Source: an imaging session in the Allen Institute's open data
# What visual cortex does when the picture goes away

When this mouse stood still, its visual cortex was more active a second after a high-contrast grating had vanished than while it was on the screen. After the grating the population first fell quiet. Then a largely different set of neurons surged, until the next grating cut them off. Running abolished the surge.

The experiment was built to find prediction errors, the responses that occur when the scene fails to move as the animal's own running says it should. Many cells did respond at such moments. Yet much of what they did is best understood by asking what a moving pattern holds down, and what is released when it stops or disappears. A quarter of the deep cells in one higher visual area, for example, were more active with no grating than with one.

## The circuit and the experiment

Primary visual cortex (V1) and the neighbouring lateromedial area (LM) are two early, reciprocally connected stages of mouse vision. Both receive signals about locomotion as well as input from the eyes. In this three-month-old male, excitatory and inhibitory neurons alike carried the calcium indicator jGCaMP8s, confined to their cell bodies. In all, 1,512 cells were followed for 72 minutes, about 9.5 times a second. They lay near 70, 190, 305 and 405 µm deep in each area, roughly layer 1, layer 2/3, the top of layer 4 and upper layer 5. Activity is given as the percentage rise in fluorescence over baseline (ΔF/F).

The head-fixed mouse had no task, and ran for 72% of the session. For 26 minutes, the coupled period, its wheel moved a vertical grating, typically at five cycles per second. Every 11 s on average the grating was interrupted for 0.35 s. It froze (a halt), vanished into grey (a blank), or turned by 45° or 90° and drifted at a fixed rate, 35 times each. Later the same interruptions came eight times each during playback, a slower prerecorded drift that ignored the wheel. The mouse also saw brief gratings in 14 directions before and after coupling, vertical gratings separated by irregular grey gaps, small patches and a noise movie.

The ordinary visual properties were in place. Of all cells, 82% distinguished grating directions and 47% had a mappable receptive field. The V1 and LM populations looked at overlapping parts of the screen. The 98 cells at 70 µm, presumably mostly interneurons, were less often tuned (42%) and were twice as active during the movie as during gratings.

## 1. At rest, a second population fills the gaps between stimuli

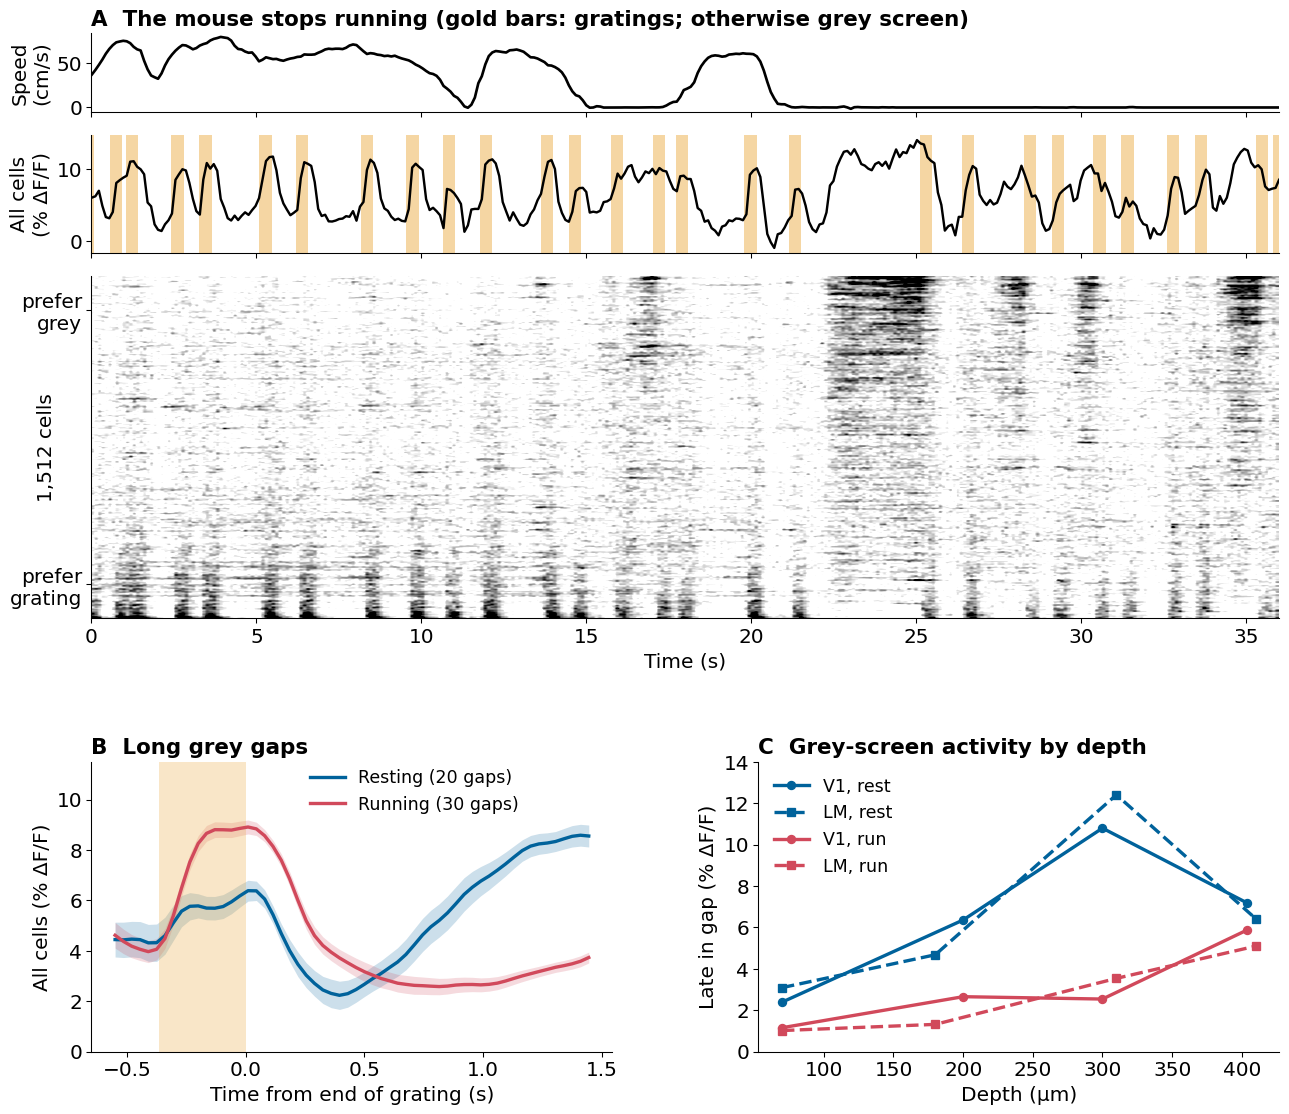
Panel A shows the change as the mouse stops, including the longest gap, with cells ordered by their preferences at other times. During running, the population followed the gratings and little else. Its mean activity was 8.7% during a grating and 3.1% a second or more into the following gap. At rest the order reversed. Activity was 6.0% during the grating, fell to 2.4% about 0.4 s after it ended, and then climbed to 8.0% (panel B). Late grey beat the grating in 16 of 20 long gaps at rest, and in none of 30 during running. Averaged over all gaps, dip included, resting activity was still lower on grey (4.4% against 5.6%).

The surge appeared in all six bouts of rest that contained long gaps. It reached half height about 0.85 s after the grating ended, in both areas. It rose reliably in 19% of cells, and was largest near 305 µm, where resting activity was about four times running activity. The deepest cells, on average, differed little between the two states (panel C).

The surge was not an echo of the grating. Its pattern across cells repeated well between earlier and later gaps (correlation 0.66), and bore little resemblance to the pattern the grating evoked at rest (0.17). Cells tuned to the vertical stripes just shown took least part, reaching 4.6% against 10% for cells that preferred horizontal ones.

Drowsiness is an unlikely cause, since the surge was as large with a wide pupil as with a narrow one (8.5% and 7.7%). Nor is it a simple shift in focus with posture. It came and went while the wheel was motionless, and consisted of calcium transients in particular cells.

Grey alone did not seem to be enough. For five minutes the screen was grey apart from one small, jumping patch. When the patch stayed away from the receptive fields for a second, the surge cells averaged only 5% at rest, against 19% in the gaps. My guess is that the surge is a delayed rebound in cells that the full-screen grating had suppressed. The distant patches may have damped it, however, and the session contained no long stretch of pure grey.

Funayama and colleagues (2015) described a late depolarisation in mouse V1, 0.4 to 2 s after a flashed grating. The timing fits, but their response favoured the flashed orientation and was not evident after flashes as long as these.

## 2. Running raises visual responses and quiets the gaps

Running is known to amplify visual responses (Niell and Stryker, 2010), and it did so here. Mean activity rose from 3.9% to 7.5% during a rapid stream of gratings, and from 4.9% to 7.9% during the movie. In the grey gaps, once the grating response had faded, running cut activity from 6.0% to 2.6%, with 76% of cells going down. The reduction held in each third of that block, so slow drift does not explain it. It was mostly the loss of the surge: on grey with only distant patches, running lowered activity much less (3.6% to 2.9%).

During the coupled period the net effect was zero: 4.9% both running and resting. This might look like cancellation of self-generated input. But running there also exchanged a stationary grating for a fast one, and so changed which cells had a suitable stimulus. During playback, where the picture was independent of the wheel, the increase returned (4.0% to 5.8%).

The quieting may reflect inhibition recruited by running. Huang and colleagues (2024, preprint) found that silencing neurogliaform interneurons raises spontaneous activity during locomotion. This session offers no direct support for that route. The cells at 70 µm, where many neurogliaform cells live, also grew quieter in the gaps during running.

## 3. Each interruption evokes its own pattern

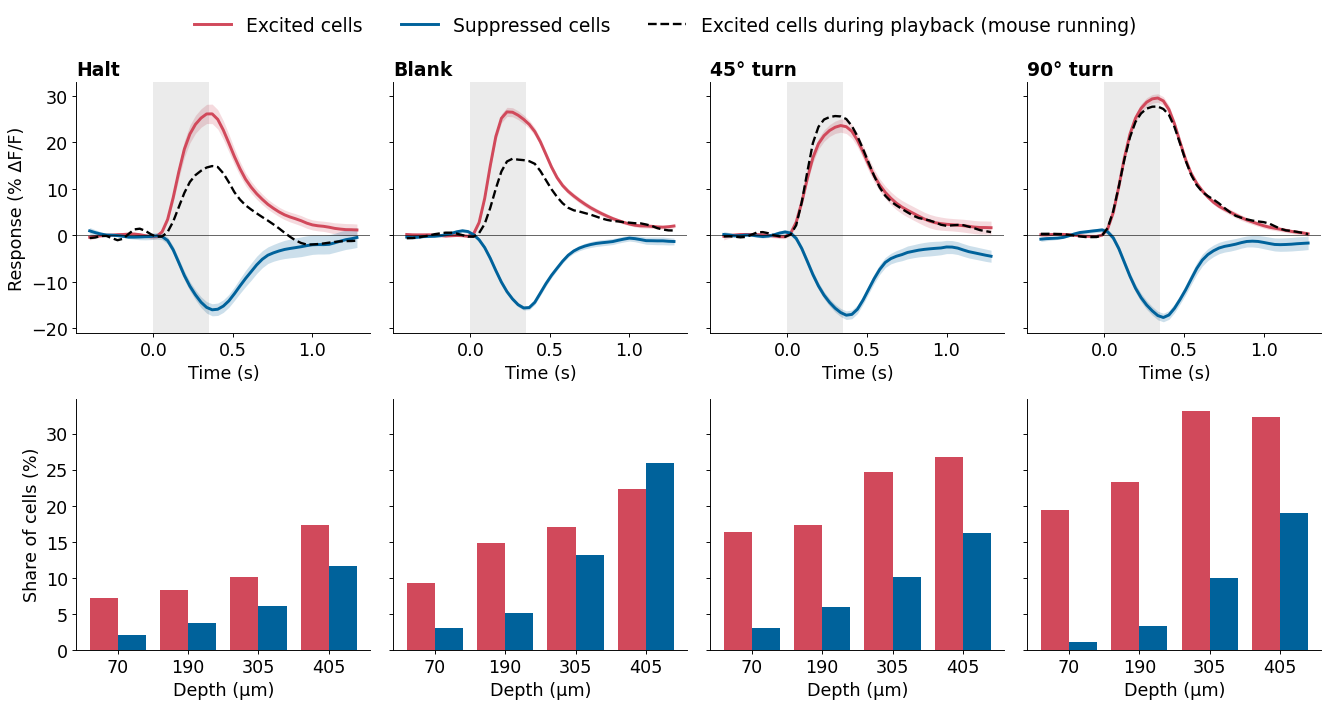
The upper row shows responses to interruptions during running, and the lower row the share of cells involved. Halts excited 11% of cells, blanks 17%, 45° turns 22% and 90° turns 29%. Each also suppressed 6–13%. Randomly chosen moments yielded essentially no responsive cells.

The groups overlapped: just over half of the halt cells and of the blank cells also answered the 90° turn. Yet there was little sign of a general surprise signal. Half the population was excited by at least one interruption, but only 22 cells by all four, against two expected by chance. Each interruption's pattern across cells was highly repeatable (0.78–0.93), while different interruptions resembled one another only weakly (0.13–0.27).

Turns behaved like ordinary visual stimuli. They recruited the cells that liked the same orientation when it was flashed (pattern correlations 0.66 and 0.58). They also worked just as well when the mouse had no control over the grating: the 90° response was 22% in both coupling and playback.

Responses to turns and blanks reached half height in 110–120 ms, and responses to halts in 155 ms. The extra delay may arise because a halt leaves the image intact, so its stillness takes time to register. V1 and LM were within 15 ms of each other, too close to order at this imaging rate. The pupil widened by 1–3% about a second after blanks and turns, too late to cause the responses.

Suppression grew steeply with depth. Blanks suppressed 5% of cells near 190 µm and 26% near 405 µm, only partly because deep cells had more ongoing activity to lose. Halt-excited cells were also commoner at depth (17% against 8%). That runs against the reported concentration of such cells in layer 2/3 (Jordan and Keller, 2020), although sparse superficial responses are easier to miss.

## 4. Halt cells see stationary stripes, and running turns up their gain

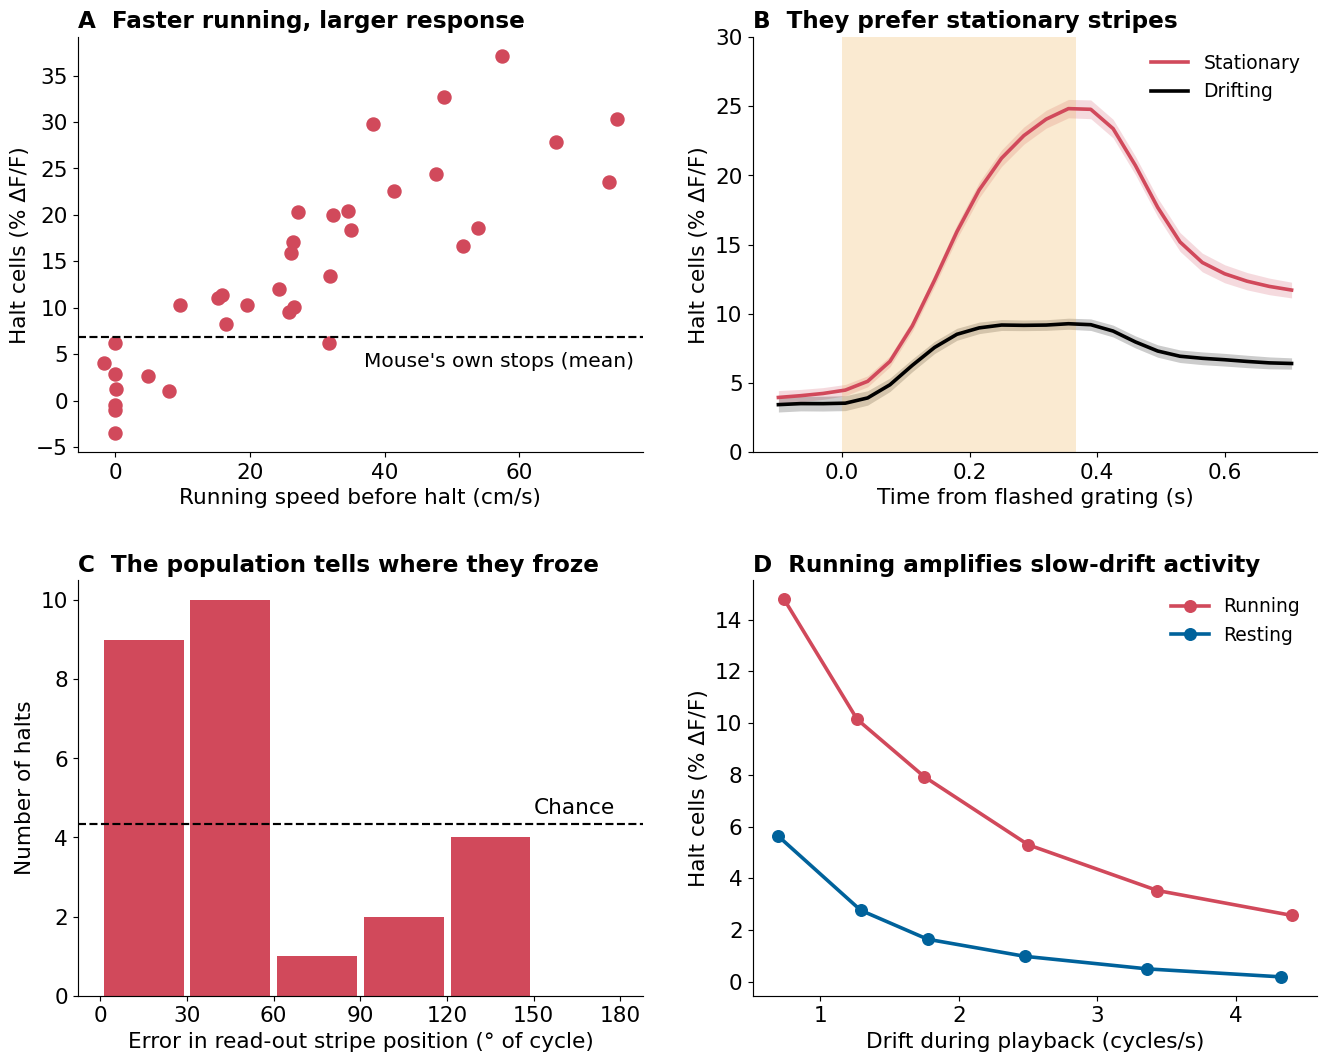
The 167 halt cells showed the classic marks of a mismatch signal (Keller and colleagues, 2012). Their response grew with running speed, from 11% below 25 cm/s to 26% above 45 cm/s (rank correlation 0.80; panel A), although faster running also meant more image motion to lose. Imposed halts evoked 18% on average, whereas 52 stops that the mouse made itself initially evoked only 7%.

Three observations show how visual these cells nevertheless were. First, they liked stationary stripes. A flashed stationary grating raised their activity by 13% over grey, and a drifting one by only 2.8% (panel B). This preference held in 83% of halt cells, against 52% of cells that ignored halts. It was already at full strength before the coupled period began.

Second, the response carried the content of the frozen image. Cells had preferred stripe positions, which showed whenever the mouse slowed or stood still. Those preferences were enough to read out where the stripes had stopped during an imposed halt. The median error was 38° of the grating's cycle, against 90° by chance (panel C), or under 3° of visual angle. Halt cells alone did equally well. A pure signal of missing speed would not contain this information.

Third, running amplified a preference that existed without it. During playback, slow drift drove halt cells more than fast drift both at rest (3.9% against 0.5%) and during running (12.4% against 3.3%; panel D). Two playback halts that found the mouse standing still evoked 6% and 11%, although no running was being contradicted.

Playback halts during running evoked about half the coupled response, but the playback also moved at half the speed. At matched drift speeds the difference shrank to 9.7% against 12.6%, which is unresolved with only five playback trials. Across all eight playback halts, the response followed the speed of the drift (rank correlation 0.76) rather than that of the mouse (0.05).

The likely mechanism is the one proposed by Muzzu and Saleem (2021): cells that prefer slow motion, with their gain raised by locomotion. Such cells are most active when the legs move and the world does not, so they can still serve as mismatch detectors. Vasilevskaya and colleagues (2023) argue that gain is insufficient, and the weaker response to the mouse's own stops leaves room for their view. Those stops, however, were gradual and removed the running gain, and the response went on climbing to about 12% over the next second.

## 5. Deep LM is rich in cells that gratings suppress

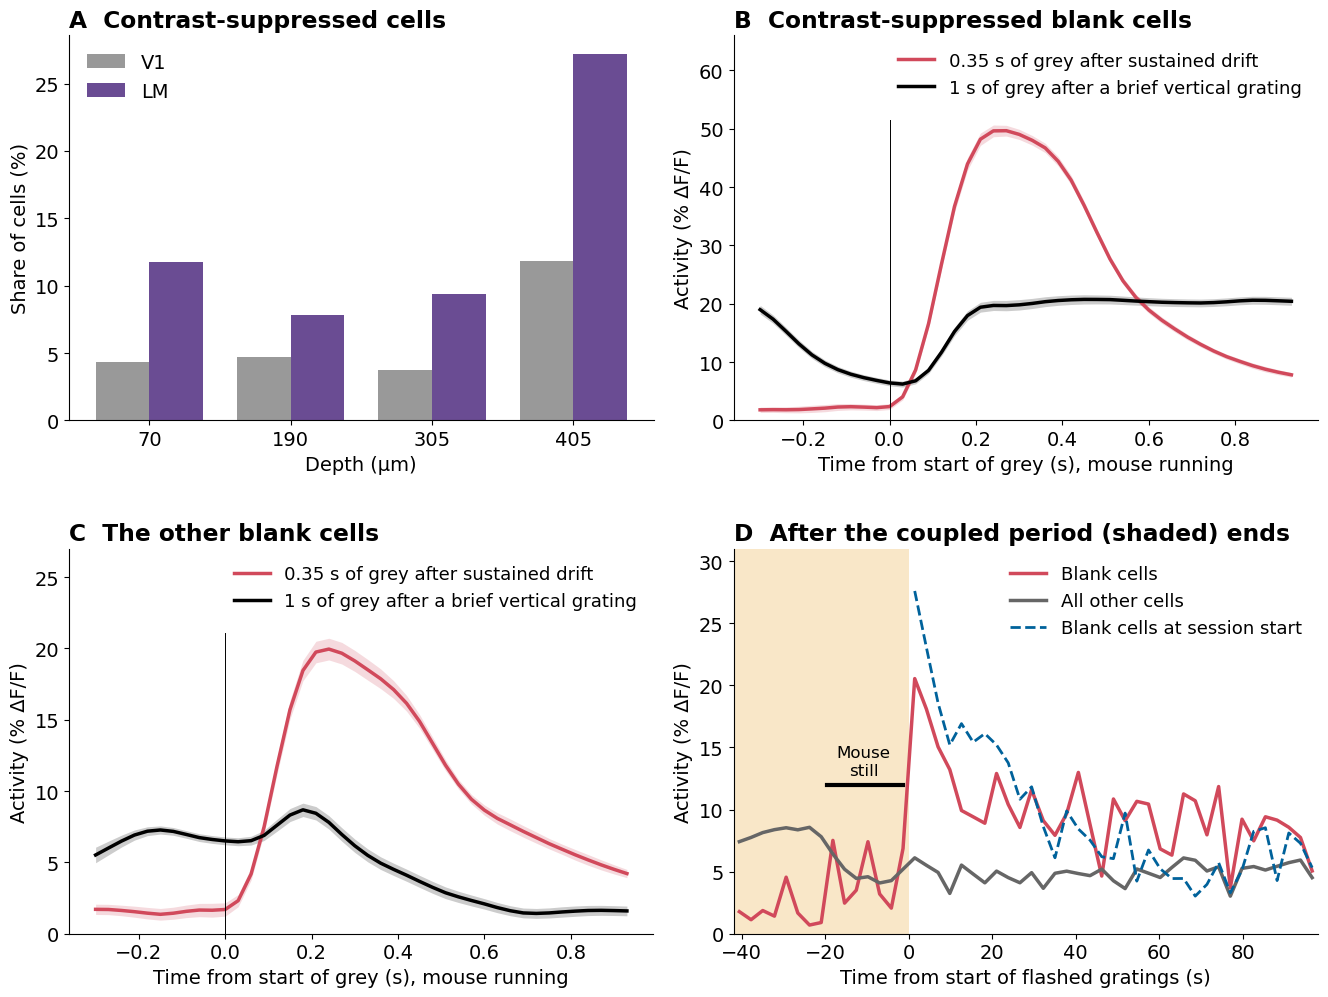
Across both areas, 146 cells were less active during gratings than during grey, for at least 12 of the 14 directions. These contrast-suppressed cells made up 27% of the deepest LM population and 12% of the deepest V1 population, against 8–12% of the rest of LM and 3–5% of the rest of V1 (panel A). They were not created by subtracting background light, since 43 of the 46 in deep LM were also suppressed in their raw fluorescence. They were intermingled with grating-driven neighbours, and they included nearly all of the ten strongest blank responders in that plane.

These cells, identified mostly while the mouse ran, behaved unlike the resting surge. Running doubled their activity on grey, from 8% to 17%, while the population as a whole fell quiet. The gaps thus held two kinds of activity: a widespread one at rest, and a sparse one during running.

VIP interneurons are known to be suppressed by high contrast and active during running (Millman and colleagues, 2020), and some of these cells may be VIP cells. But that class is too rare to supply a quarter of a deep layer. I suspect that most are pyramidal cells with a steady drive, overridden by broadly tuned inhibition whenever a large pattern is present. With one field per area, the excess in LM could be a property of this particular patch.

## 6. A blank releases over twice as much activity after sustained motion

Blanks during coupling excited 258 cells, of two kinds. Seventy-four were contrast-suppressed cells. About a quarter of a second into a blank they reached 45%. At the same delay after a brief grating of the same orientation they reached only 19%, and stayed near that level through a full second of grey (panel B).

The other 184 did not like grey while the mouse ran. A quarter of a second after a brief grating they stood at 7%, and then decayed to 2%. Yet the same grey screen drove them to 18% when it interrupted sustained drift (panel C). What these cells reported depended on what had come before.

Unlike the halt response, the blank response did not grow with running speed. It averaged 20% during running, and only 7% when the mouse and the grating were both still. Motion of the image seems to be what mattered, because two playback blanks at rest evoked 17%. The response also appeared to need recharging. It was 15% when the previous blank lay less than 10 s back (four trials), and 21% after more than 30 s.

One result leaves room for a role of coupling. Six playback blanks during running evoked only 12%. But playback was slower, and the two weakest came in its first 20 s, before much drift had accumulated. The other four averaged 16%.

A plausible mechanism is rebound. Sustained drift holds these cells down while they, or their inputs, grow more excitable, and removing the grating exposes that excitability. This would produce a response to the unexpected absence of a stimulus without any prediction from the motor system.

## 7. The long grating leaves little lasting trace

The start of the coupled period fits this push and pull. The cells that blanks suppressed were those driven by the drifting grating. They leapt to 31% when it began and adapted to about half that within a minute. The blank cells meanwhile sank from 7% to about 3% and stayed low.

When the coupled period gave way to flashed gratings, the blank cells jumped to 20%. They fell to 10% within 15 s and later settled near 7.5%, while other cells barely changed (panel D above). This may be a rebound, but it happened only once, just as the mouse set off after 18 s in front of a motionless grating. Ten other running onsets lifted the same cells to just 7–13%, which argues against running as the whole cause. Novelty is a stronger rival. With no long grating beforehand, these cells reached 28% in the session's opening seconds, when other cells were also unusually active.

No lasting, orientation-specific fatigue followed. Beyond the first 40 s, cells preferring vertical gratings responded 20–26% more strongly than before coupling, and cells preferring horizontal gratings 17–23% more strongly. The shared increase may reflect a mouse that was running faster, with a wider pupil. Twenty-six minutes of one orientation had left the balance between the two essentially unchanged.

## What to take from one mouse

In this session, responses to interruptions were largely specific to what appeared on the screen, scaled by running and shaped by the preceding seconds. Inhibition and rebound are inferences, since calcium imaging shows neither directly and cell types were not identified. The two observations most worth seeking in other animals are the resting surge, which rests on 20 long gaps, and the concentration of contrast-suppressed cells in deep LM. Both imply that the grey between stimuli is not a neutral baseline: it has its own active populations, and running decides which of them is heard.

